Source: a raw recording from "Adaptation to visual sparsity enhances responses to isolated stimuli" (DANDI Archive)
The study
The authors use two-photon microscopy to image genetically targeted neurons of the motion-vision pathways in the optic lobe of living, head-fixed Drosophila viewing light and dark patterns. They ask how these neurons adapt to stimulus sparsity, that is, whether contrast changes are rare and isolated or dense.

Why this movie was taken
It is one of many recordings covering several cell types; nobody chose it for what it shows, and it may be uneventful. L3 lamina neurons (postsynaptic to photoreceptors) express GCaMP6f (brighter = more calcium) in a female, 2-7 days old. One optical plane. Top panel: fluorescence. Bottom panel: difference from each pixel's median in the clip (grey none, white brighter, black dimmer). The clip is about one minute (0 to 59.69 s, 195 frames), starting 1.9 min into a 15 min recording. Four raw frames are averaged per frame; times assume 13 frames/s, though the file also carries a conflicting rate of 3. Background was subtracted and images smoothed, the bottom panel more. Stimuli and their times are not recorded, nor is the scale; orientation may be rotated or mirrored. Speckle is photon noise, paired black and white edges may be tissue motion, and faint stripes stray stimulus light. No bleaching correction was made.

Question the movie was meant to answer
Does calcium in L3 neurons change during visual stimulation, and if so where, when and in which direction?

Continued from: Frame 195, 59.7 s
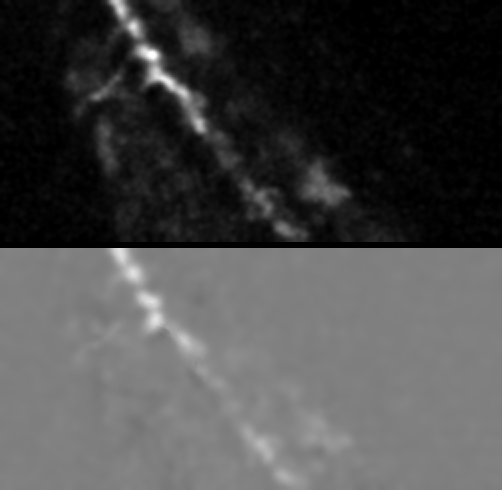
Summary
L3 neurons report luminance to the fly's motion pathways. From other work, light makes photoreceptors release histamine, which hyperpolarizes L3; dimming relieves this and raises calcium in its terminals, and L3 can hold that signal for seconds (PMC8967382). Here GCaMP6f along the band, probably a row of neighbouring L3 terminals, passed through three phases. For the first 14 s it stayed raised: the short process and far stretch at roughly twice their one-minute medians, the strands at about 1.6 times, the band at about 1.2 to 1.7 times, with fast shared dips and a larger one at 12.6 s. Between 14.2 and 15.7 s all of these collapsed to or below their medians. For the next 38 s calcium stayed low, interrupted by short rises near 21.5, 25.5, 29.8, 33.5, 37.8, 42.2 and 47.1 s; the largest, at 29.8 and 37.8 s, reached about 20 to 40%. From 54 s the swings became faster and larger, peaking at 55.4, 56.6 and 58.5 s. The large patch on the opposite flank followed little of this.

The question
L3 calcium very probably changes, in both directions and across most of the visible band, short process and strands. The clearest change is the fall from the early raised level, which passed its halfway point in every one of these processes within about a quarter of a second, near 14.6 s. It remains when sideways movement is allowed for, no step in brain position accompanies it, and the large patch lost only about a tenth and did not blur, so movement is a poor explanation for it. The rises at 29.8, 37.8, 56.6 and 58.5 s are also well supported. Bleaching cannot explain the rises, and the step is too fast for it. Movement in depth probably shaped the dip at 45.2 s, and perhaps the loss at 22 to 24 s, when the patch dimmed too. Another fly's L3 recording shows the same kind of pattern, a high level with swings, an abrupt fall and then isolated rises, while its patches likewise hardly follow. Without stimulus times, I can't call any change a visual response or give its polarity to light.

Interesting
First, the high and low periods look like different states, with a raised level ending in one shared step. A change of stimulus block, for example from dense or dark to sparse or bright patterns, would fit, but that is a guess. The stimulus log for the full 15 min recording would test it: steps should fall on block boundaries.

Second, the larger rises in the low period are about eight seconds apart, near 21.5, 29.8, 37.8 and 47.1 s, with smaller ones roughly halfway between. The brain's sideways movement doesn't share that spacing, so a repeating stimulus is plausible. Confidence is moderate to low, because only about four cycles are seen; a longer stretch aligned to the stimulus would settle it.

Third, the strands fall slightly before the band in the large events, by about 0.1 to 0.2 s, less than one frame. In the other fly the processes on the same side usually lead by a similar amount. Calcium may clear faster from thin processes, or columns may brighten in sequence; tilt could mimic both. Confidence is low to moderate. Faster imaging during full-field flashes would tell: a lag from clearance should persist, and one from stimulus position should vanish.

